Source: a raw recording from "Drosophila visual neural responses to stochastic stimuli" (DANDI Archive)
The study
The authors alter ion channel expression in single cell types of the fly's motion-detection circuit and ask how the timing of excitatory and inhibitory inputs relates to the speed tuning of the direction-selective cells T4 (light edges) and T5 (dark edges). T4 receives excitation from Mi1 and Tm3 and inhibition from Mi4 and CT1.

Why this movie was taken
It is one of many recordings collected to compare manipulated flies with controls. By its label this female is a genetic control (Mi1 driver, no manipulation). T4 and T5 in the optic lobe of a living fly carry GCaMP6f (brighter as calcium rises), imaged by two-photon at 930 nm. Left: fluorescence, fixed contrast. Right: dF/F against each pixel's 25th percentile in the clip, from -56.8% (black) to +568% (white), dim pixels damped. The session included sine-wave gratings, but the stimulus and its times in this clip are not stored. The clip covers 0 to 59.69 s of a longer recording; each frame averages 4 raw frames (about 0.31 s, assuming 13 Hz; the series header says 3 Hz), hiding faster changes. Stored frames appear already motion-corrected, so black margins and jumps can occur; horizontal stripes or uniform flicker are probably stray stimulus light. No bleaching correction; scale not recorded; orientation may be rotated or mirrored.

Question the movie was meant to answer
Does the calcium signal of T4 and T5 cells change in this control fly during the visual session, and if so where and when?

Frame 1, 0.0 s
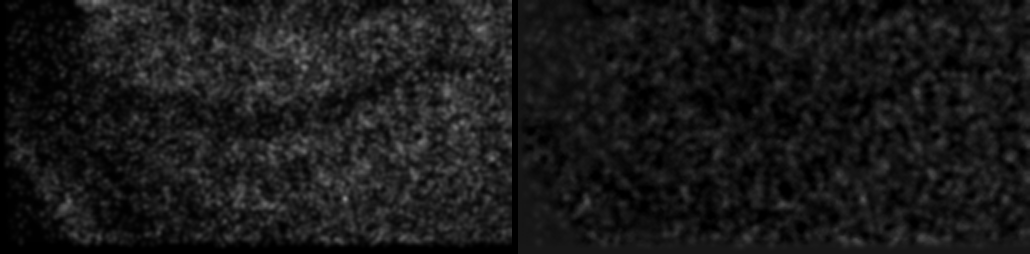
T4 and T5 cells, the first strongly direction-selective neurons in the fly's motion pathway, are at low calcium as the clip opens. Their GCaMP6f fluorescence is dim and grainy, and dF/F stays near or slightly below baseline across the tissue with no coherent patch of activity; the speckle is mostly photon noise. Two broad bands of labelled neurites flank a darker, curved seam. These are probably layers of T4/T5 terminals in the lobula plate, where, from other work, each of four layers receives cells tuned to one cardinal direction, but the frame alone cannot confirm the neuropil or which layer is which.

Each T4 dendrite in the medulla samples neighbouring points of the visual field. Mi1 and Tm3 excite it, while Mi4 and CT1 inhibit it at offset positions and with different timing, so a light edge moving the preferred way depolarizes the cell and calcium enters. T5 does the equivalent for dark edges in the lobula.

The study changes ion channels in single cell types to shift these timings and speed tuning. This fly carries the Mi1 driver without manipulation, so it should show normal responses. A grating in the preferred direction would be expected to raise calcium in matching layers or retinotopic patches, but stimulus times are unknown.

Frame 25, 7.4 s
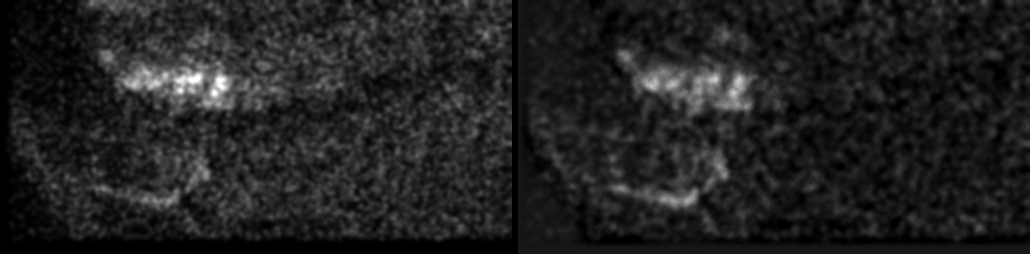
A group of neighbouring T4 and/or T5 processes is now strongly active. By 7.4 s calcium has risen steeply, with dF/F up to a few hundred percent, in a strip of closely spaced clumps along the seam-side edge of the upper band. A thinner, bent line of neurites in the lower band lights up on the same side. The clumps are probably terminals or dendritic tufts of adjacent columns. The rest of the tissue stays near baseline, which argues against stray light and suggests excitation of cells viewing one part of visual space, perhaps by a passing edge. The stimulus is unknown, so spontaneous activity remains possible.

Smaller, brief transients came first: in the upper band at 1.2 s, in both bands at 2.5 s and beside the seam at 4.9 s, with near-quiet at 6.2 s. Different cells therefore responded in turn. The thin neurite line makes my lobula plate reading of both bands less certain: the two sites could be different layers, or different compartments of the same cells.

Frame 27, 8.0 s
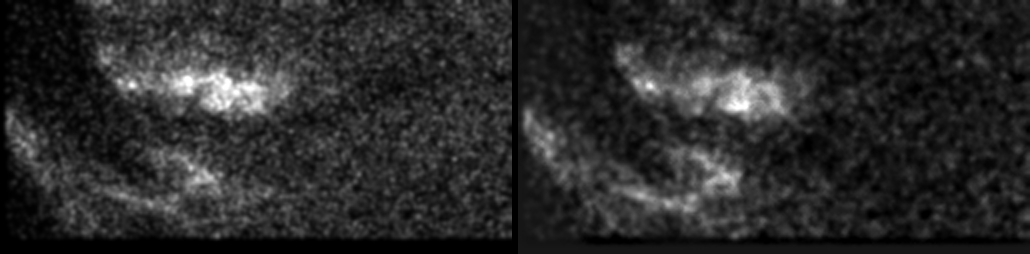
Calcium activity is recruiting more T4/T5 processes in both bands. In the seam-side strip, peak dF/F shifts along the layer, away from the tissue margin. The clumps nearest the margin fade somewhat but stay above baseline, while the next ones brighten by 7.7 s and are strongest at 8.0 s. Over the same 0.6 s, the bend of the lower neurite line fills out into a wider tuft, and processes along the outer margin, weak at 7.4 s, become clearly active.

Neighbouring columns view neighbouring points in space, so this sequence fits an edge crossing their receptive fields, with GCaMP6f's slow decay keeping earlier cells bright. Staggered onset under a broader stimulus is also possible, and a slight tissue shift could account for some change in clump shape. The far part of both bands stays quiet, so recruitment remains local. The widening tuft suggests that the lower line is part of a group of processes rather than a single neurite.

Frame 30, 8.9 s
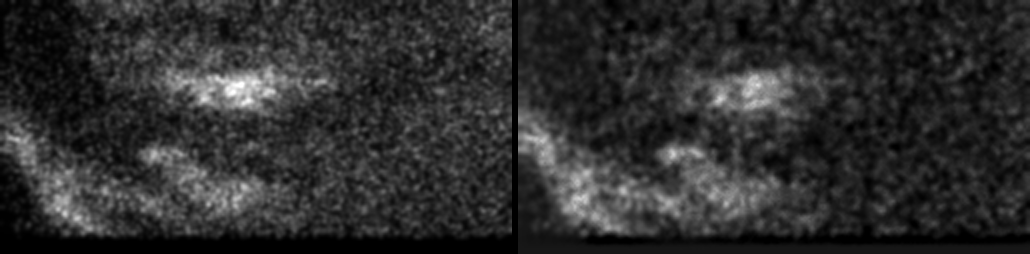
Activity is now shifting from the seam-side strip to the lower band. In the strip, the processes nearest the margin lose their calcium signal over 0.9 s. The central clumps stay active but weaker in dF/F, leaving a shorter core with only faint signal beyond it. Below the seam, the outer-margin processes brighten further from 8.3 s and fill a broad zone by 8.9 s, while the neurite group nearest the seam peaks around 8.3 s and then becomes diffuse.

The two bands therefore follow different time courses, as expected if they hold cells with different preferred directions or receptive fields, though the stimulus is unknown. Fading probably reflects declining excitation plus calcium clearance and GCaMP6f decay.

The sharp bent line dissolves between 8.3 and 8.9 s as the tissue shifts slightly, so movement out of focus may contribute. Within the strip, the centre of activity keeps moving away from the margin at close to its earlier pace while the tissue drifts slightly the other way. Drift therefore does not explain the advance, and successive neighbouring columns crossed by a moving edge remain a good reading. The far tissue remains quiet.

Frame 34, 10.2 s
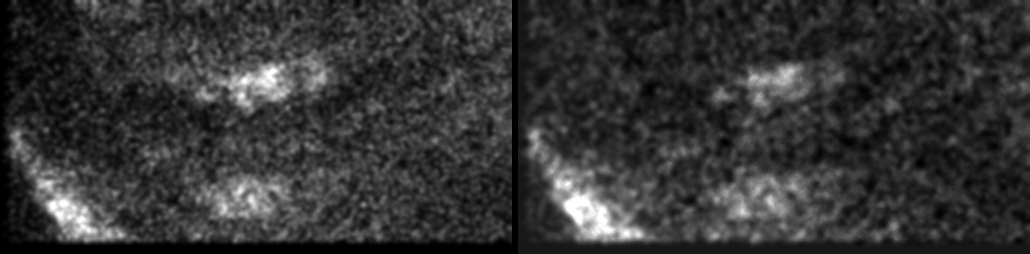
The outer-margin processes now carry the strongest calcium signal, while the seam-side neurites of the lower band fall quiet. By 9.2 s the diffuse activity at the margin has condensed into a narrow strip, with its brightest cluster at the deep end. That cluster stays high through 10.2 s, suggesting sustained or repeated excitation rather than one brief event. The neurite group below the seam fades in turn, faint by 9.8 s and nearly gone at 10.2 s, while a separate patch deeper in the band grows to a moderately strong signal.

In the upper strip, the core weakens by about a third, processes nearest the margin fall almost silent, and those at its far end join from 9.5 s. The centre of activity has thus moved farther along the layer; tissue displacement accounts for only a small part of this advance.

The lower band contains at least two groups with different time courses, so treating it as one unit was too simple. They could be different direction layers or different retinotopic positions. Fluorescence outside the labelled tissue has also begun to climb, probably stray light from a brightening display. It adds a little to dF/F everywhere but cannot make neighbouring groups rise and fall in turn.

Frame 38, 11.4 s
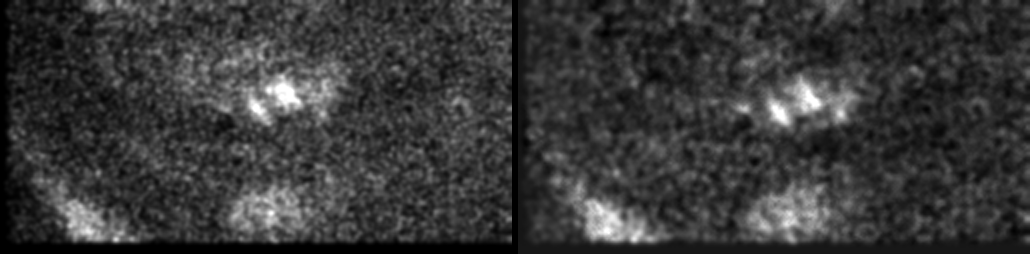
The outer-margin processes are now losing calcium while activity in the upper strip strengthens again and moves farther along, so the balance swings back toward the upper band. The margin strip is still bright at 10.5 s, then its shallow end fades and its deep cluster loses nearly half its signal by 11.4 s. The upper core, diffuse at 10.5 s, resolves into clumps that peak near 11.1 s, and its neighbours toward the far end are strongest at 11.4 s. The two compact, intense spots then visible are probably terminals or dendritic tufts of a few neighbouring cells. Part of that sharpening could be a focus change.

The deeper patch of the lower band stays active throughout. A sudden tissue shift at 11.4 s displaces it and the upper core alike, but over the whole interval since 7.4 s the strip's active centre has moved by about one strip length, far more than the tissue drifts, so recruitment really passes between columns.

Most sites along the strip stay high for about one to two and a half seconds, compatible with brief excitation followed by GCaMP6f decay. The middle of the core stays high for about 4 s, longer than decay alone would be expected to allow, so its excitation is probably prolonged or repeated.

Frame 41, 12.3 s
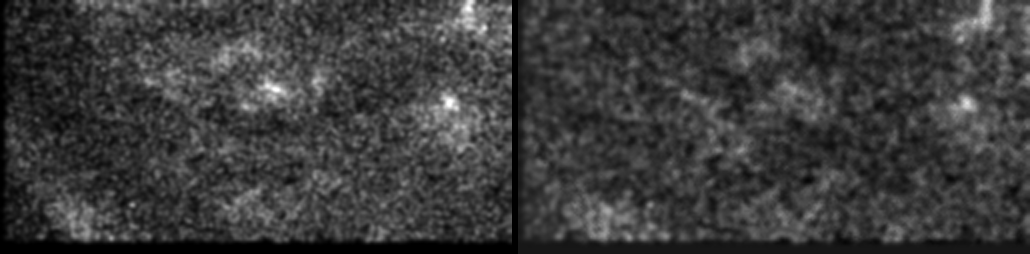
Calcium is now falling together in the three groups of T4/T5 processes that were active, while a previously quiet part of the tissue starts to signal. By 12.3 s the upper core, the deep patch of the lower band and the deep margin cluster each retain only about a quarter to a third of their signal near 11 s. That speed fits calcium clearance and GCaMP6f decay once excitation weakens. The core's remaining fluorescence is a residual calcium signal on top of a bright resting level.

At the far end, away from the margin, two compact spots are clear at 12.3 s after almost no signal at 12.0 s. They could belong to cells viewing another part of space, so drive may have moved there. No activity is seen crossing the gap, although the far end lies in the direction in which the strip's activity had been moving. A focus shift, suggested by the blur at 12.0 s, could contribute to the fading and the new spots.

Fluorescence outside the labelled tissue has risen nearly threefold since 8 s, probably stray light from a brightening display. It lifts dF/F across the whole field, so only signals above their surroundings can be read as calcium, and it suggests that the visual scene is changing during this bout.

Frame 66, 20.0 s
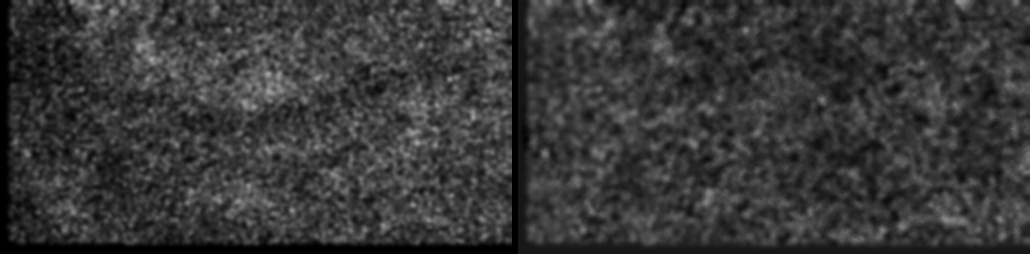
The T4/T5 population has ended its bout of activity and returned to near rest, after one last strong response at the far end. There, the two sites that had just begun to signal grew by 13.5 s into intense clusters, probably one on each side of the seam, while the upper core and margin strip were already quiet. This growth makes a focus shift alone a less likely cause of the new spots than I allowed. Paired activation across the seam would fit two layers viewing a similar part of space.

By 14.8 s the clusters had fallen to a faint trace and by 16.0 s they had gone, fitting brief excitation followed by calcium clearance and GCaMP6f decay. A small upper-band spot near the margin appears from 16.9 s, is clearest at 18.2 to 18.5 s and has mostly faded by 20.0 s.

Fluorescence outside the labelled tissue rose with the bout, reached a plateau by about 15 s and held it to almost 20 s, probably because the display had become bright and stayed so. Most T4/T5 cells are therefore quiet under steady light, as expected of cells driven by moving bright edges (T4) and moving dark edges (T5) (PMC7069908). The broad, even dF/F during this quiet comes largely from that stray light, not from calcium.

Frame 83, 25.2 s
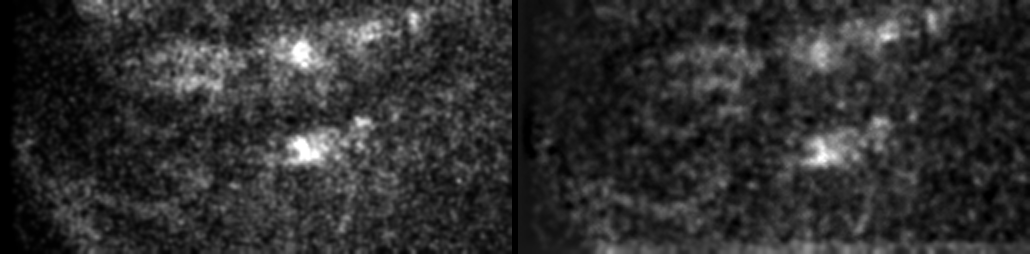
The T4/T5 population has left its quiet period and entered a second strong bout, so the silence near 20 s was a pause, not a loss of responsiveness. Weak, short transients came first: in the lower band at 20.9 s, in the upper band near the margin at 21.8 to 22.8 s, and at the far end by 22.8 s. By 23.4 s mainly the far-end site was still clear. Calcium then rose steeply on both sides of the seam between 23.4 and 24.6 s, with the lower tuft and neurite line joining more weakly.

Activity then travels in opposite directions in the two bands: away from the margin in the upper band, and from the far end toward the margin in the lower band. Tissue drift would move both the same way, so different neighbouring cells are being recruited. The opposite shifts complicate my matched-layers reading: the bands may have different spatial maps or direction preferences, or be different T4/T5 compartments. At 25.2 s the lower band holds one intense cluster; the upper spot opposite it has only modest dF/F, and stronger upper responses lie farther along.

Stray light outside the tissue falls from its plateau to almost its dark level during this bout. A dimming display or a passing dark edge is therefore a likely stimulus, and would favour T5, but the cell type is not resolved.

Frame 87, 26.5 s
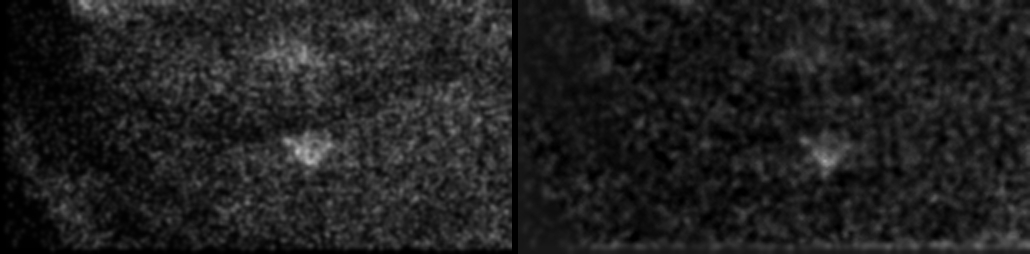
The second bout is ending, and the middle of the upper band of T4/T5 processes shuts down before the lower band. In the upper band, dF/F of the central spot is already weaker at 25.5 s, while its neighbour toward the far end peaks then, loses nearly half its signal by 25.8 s, keeps about a third at 26.2 s and is weak by 26.5 s. The lower cluster peaks at 25.5 s, is more compact but still intense at 25.8 s, and declines in steps to half its peak at 26.2 s and a third at 26.5 s. That fall, within about a second, fits excitation ending, followed by calcium clearance and GCaMP6f decay.

The central upper sites peak roughly 0.6 s before the lower cluster, but those toward the far end peak with it. The difference therefore lies between groups of cells rather than cleanly between bands, perhaps because their receptive fields or preferred directions differ.

Stray light outside the tissue is already close to its dark level and changes little here, so it does not cause the fading. The resting texture of the upper band blurs from 25.8 s, so a focus shift may exaggerate it.

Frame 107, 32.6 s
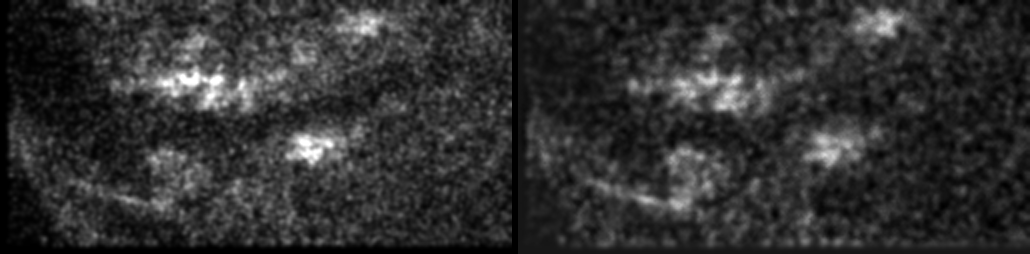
T4/T5 cells have gone from rest to a third, broader bout that again recruits the cells active in the first. Residual calcium in the lower band fades after 26.5 s, apart from weak patches at 27.4 and 28.6 s, and both bands are near baseline at 29.5 to 30.5 s. By 31.7 s far-end processes in the upper band respond strongly, with weaker spots in the lower band. Less than a second later the seam-side strip, a lower-band cluster, and the tuft with its thin neurite line are all active.

The strip and line were last strong together near 8 s, so the same cells or layers were probably driven again. The upper far-end activity moves toward the margin while the lower cluster stays put, which argues for new cells rather than drift. Far-end cells lead this time, whereas they came last in the first bout, so the moving pattern may differ.

Stray light outside the tissue stays at its dark level until about 32 s, then begins to climb as it did about 24 s earlier when the strip first fired. The far-end response at 31.7 s precedes that climb, while the strip's return coincides with its start. A repeating display sequence is therefore likely, although what it shows is not recorded.

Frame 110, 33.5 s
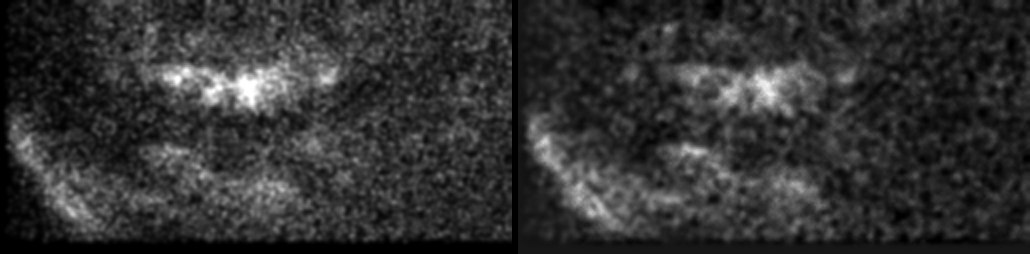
T4/T5 activity is passing from the far-end cells to the processes along the outer margin, repeating part of the first bout's order. The upper far-end spot is faint by 32.9 s, and the lower cluster dims stepwise until almost gone at 33.5 s, consistent with ended excitation, calcium clearance and GCaMP6f decay. Meanwhile the margin processes brighten from 32.9 s into a long strip. The neurite line and tuft remain active until 33.2 s, then weaken as a diffuse deeper patch appears in the lower band.

In the upper strip, the strongest dF/F moves away from the margin while the strip's near end holds its position, so successive neighbouring cells, rather than drift, probably account for the shift. The strip-and-line-then-margin order also occurred near 8 to 9 s, and the strip's activity moved the same way at a similar pace. Both times, light outside the tissue was starting to climb. That recurrence favours a visual drive over spontaneous activity and fits a bright edge crossing neighbouring receptive fields, although slight focus changes contribute.

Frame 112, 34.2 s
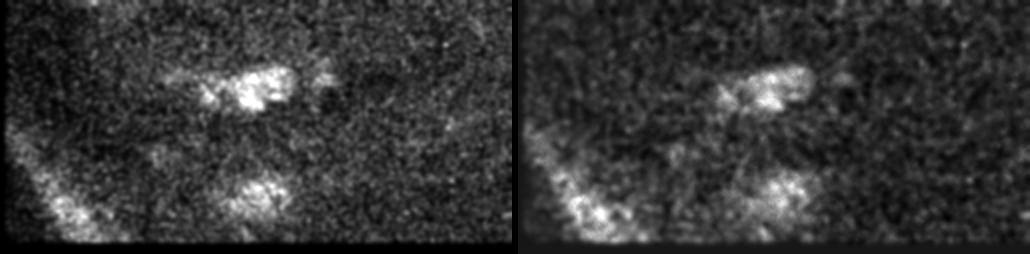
The third bout is continuing to move through the T4/T5 population, and it now resembles the first bout near 10 s. In the upper strip, processes nearest the margin fade while those just farther along stay strong, leaving a compact core and carrying the centre of activity farther from the margin. Along the outer margin, the shallow end dims as the deep cluster brightens and widens. The seam-side tuft of the lower band drops to a faint trace, while the deeper patch, diffuse at 33.5 s, grows steadily into a strong cluster.

Because some sites rise as their neighbours fall, a uniform brightness change or drift cannot explain the pattern; the crisper texture at 34.2 s is probably partly refocusing. Stray light outside the tissue is climbing meanwhile and adds evenly to dF/F everywhere. The same handover from tuft to deep patch and along the margin in two bouts suggests a repeated stimulus driving cells with neighbouring receptive fields in order. The deep patch is about as strong as it was near 10 s, so the cells respond with similar strength to the repeat.

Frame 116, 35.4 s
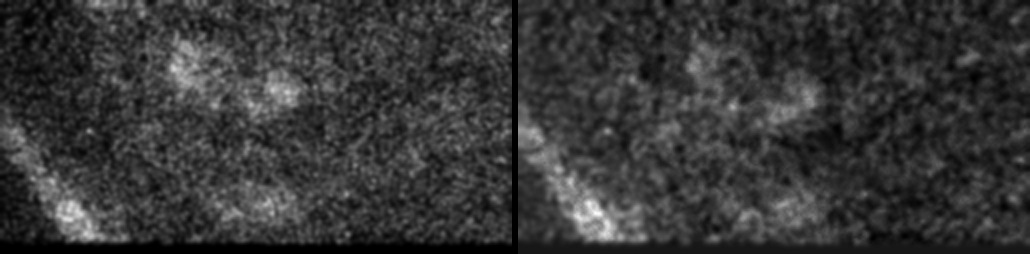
The third bout of T4/T5 activity is winding down in the upper core and deep patch, while the outer-margin processes stay active. The core weakens stepwise from 34.5 s to about half its strength by 35.4 s. The deep patch is still strong at 34.5 s, then also falls to about half. This gradual fall over roughly a second fits waning excitation followed by calcium clearance and GCaMP6f decay. The margin strip holds its signal through 35.1 s and is narrower at 35.4 s, with its deep cluster still bright, so a general loss of focus or light cannot explain the other fading.

In the upper band, processes nearer the margin and farther from the seam emerge from 34.8 s, but their dF/F rises only modestly. A focal shift exposing brighter resting neurites probably contributes, alongside perhaps weak recruitment.

The ending differs from the first bout, when the margin faded as the upper core and its neighbours strengthened again near 11 s. Activity also does not go on to the far end as it had begun to at the matching time in the first bout. The repeat I proposed is therefore only partial, even though stray light outside the tissue climbs in much the same way.

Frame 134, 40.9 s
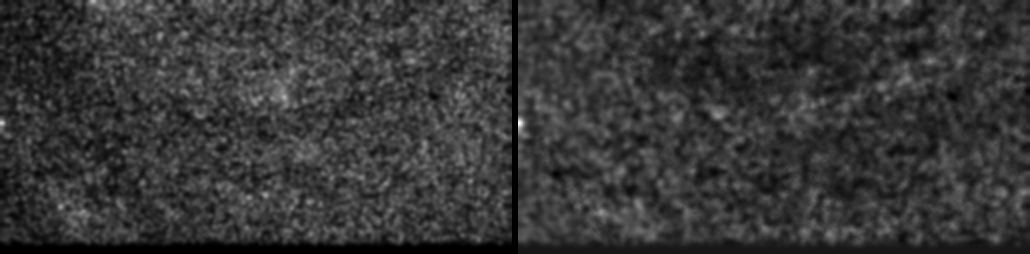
The third bout has ended and the T4/T5 population is back near rest, with the outer-margin processes among the last to fall quiet. Along the margin, calcium retreats from the shallow end: by 36.3 s mainly the deep cluster is still strong in dF/F, by 37.2 s only a trace remains, and by 39.1 s it is close to baseline. The deep patch and the upper core are already nearly silent at 36.3 s. This staggered decline fits excitation ending at different times in different cells, followed by calcium clearance and GCaMP6f decay.

The upper-band site nearer the margin keeps a modest dF/F until 37.2 s, while its raw fluorescence is still visible at 38.2 s. That supports a bright resting signal with weak activity on top.

Light outside the labelled tissue has meanwhile reached the same plateau as at 15 to 20 s and stays there, so the cells again fall quiet once the display is steadily bright. The far-end sites that fired late in the first bout stay silent this time. Blurring from 39.1 s could be a focal shift that hides weak responses, although stray-light noise also lowers contrast. The faint line along the far seam at 40.9 s is best explained by this added light, which gives a larger dF/F where resting fluorescence is low, and is not a new response.

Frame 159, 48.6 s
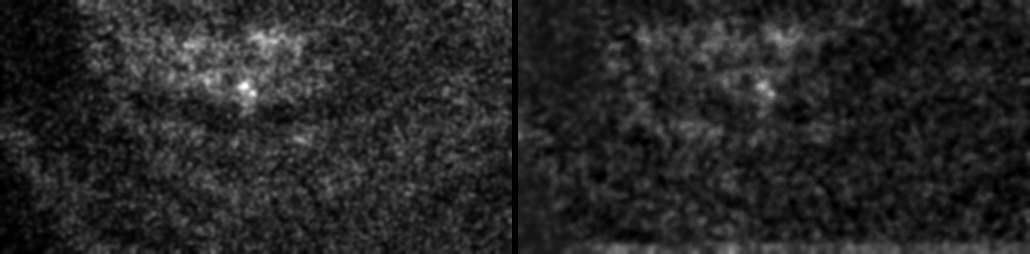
The T4/T5 population stays near rest for several seconds under steady light, then enters a fresh bout centred on the upper band as the display light dims. The seam-side core already exceeds its surroundings at 41.5 to 42.5 s by more than stray light can explain, so weak activity is likely, with refocusing a possible contributor. Processes at the extreme far end show modest signal at 43.4 and 44.9 s, though displacement at the field edge could contribute.

From 46.2 s calcium rises beyond the core and in the lower band's deep patch. By 47.4 s the strip, a second group farther from the seam, and a short neurite line with a small tuft are active. The core peaks at 47.7 s, about as strongly as in the second bout, and keeps about two thirds of that signal at 48.6 s, when the line has gone.

Activity moves toward the margin in the upper strip, and from deep patch to tuft below, opposite to the first and third bouts. The margin itself stays quiet. Stray light outside the tissue falls throughout, as it did in the second bout about 24 s earlier. A dark edge or dimming pattern moving another way could explain this and would favour T5, but the stimulus is not recorded. Texture changes may inflate dF/F, yet the ordered shifts favour real excitation.

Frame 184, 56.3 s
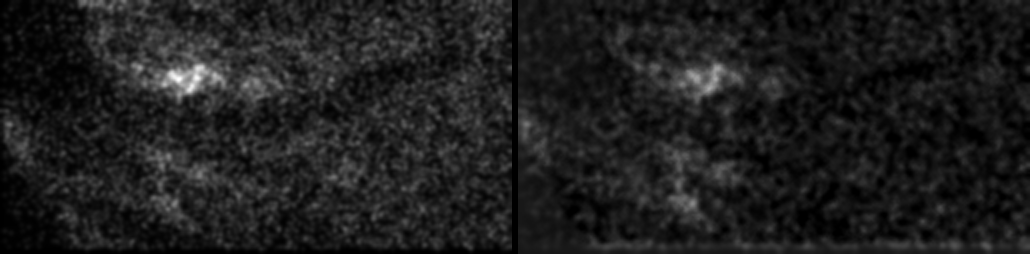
The T4/T5 population falls quiet again, then begins another bout that recruits the same groups as the first and third. The response that peaked near 47.7 s fades almost completely by 50.5 s, its last weak signal lying near the margin. One compact upper-band site farther from the margin flashes at 51.1 s and is gone by 52.3 s. Both bands then stay near baseline through 55.1 s, as stray light outside the tissue settles at its dark level. By 56.3 s calcium has risen in a tight clump of seam-side processes, with a weaker group just beyond it, in a branching lower-band tuft, and modestly along the outer margin. The far tissue stays quiet and the stray light has not yet risen, so light or focus alone is an unlikely cause.

Strip and lower neurites began firing near 7, 32 and now 56 s. The stray light repeats with nearly the same period, about 24 s, independently of the tissue, so a repeating display sequence driving the same cells is more than a guess from three events. The activity at 47.4 s, in which strip and line were also active, fits this cycle too: like the second bout, it fell in the dimming part.

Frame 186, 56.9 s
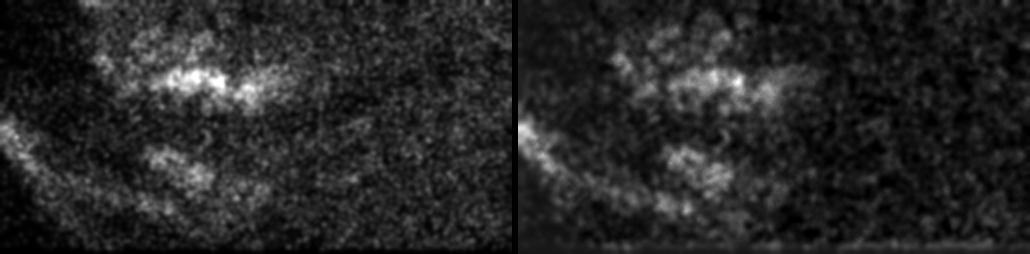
The fourth bout is spreading through the T4/T5 population, with the outer-margin processes joining while the earlier groups are still active. Along the margin, dF/F rises from a modest patch to a strong strip by 56.6 s and stays high at 56.9 s. The seam-side strip holds its active clumps as neighbours farther from the margin strengthen, and the lower-band tuft builds into a compact, two-part cluster, still joined toward the margin by the faint neurite line seen in earlier bouts.

Margin recruitment shortly after the strip also occurred near 8 and 33 s, each time as light outside the tissue was starting to climb from its dark level. This supports a roughly 24 s stimulus cycle driving neighbouring receptive fields in order, with a brightening edge the likely cause at this stage. Upper-band processes farther from the seam are more clearly resolved at 56.9 s as texture sharpens, so refocusing probably contributes there, but their signal also rises as it did near 7.7 s. The far tissue stays quiet, so the recruitment remains local.

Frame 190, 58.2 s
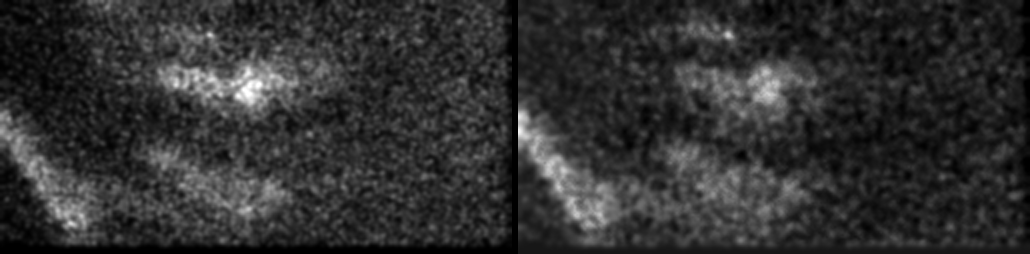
Activity in the fourth bout is moving in order through three groups of T4/T5 processes. In the upper strip, the clumps nearer the margin weaken while a neighbour farther along becomes the strongest site by 57.8 to 58.2 s. In the lower band, the tuft is compact and brightest around 57.2 to 57.5 s, then gives way to a diffuse, deeper patch. Along the margin, dF/F strengthens by 57.5 s, then extends to a broad deep cluster at 58.2 s while the shallow end stays active.

The same handovers occurred near 10 and 34 s. This third recurrence, again about 24 s later and again while light outside the tissue is climbing, strengthens the case for a repeated stimulus crossing neighbouring receptive fields, although its content is unrecorded. Blurring at 58.2 s suggests a focal shift, which may exaggerate the diffuseness, but opposite changes at nearby sites favour real recruitment. The deep margin cluster now lies apart from the neurite line running toward the lower band, so the two are probably separate groups.

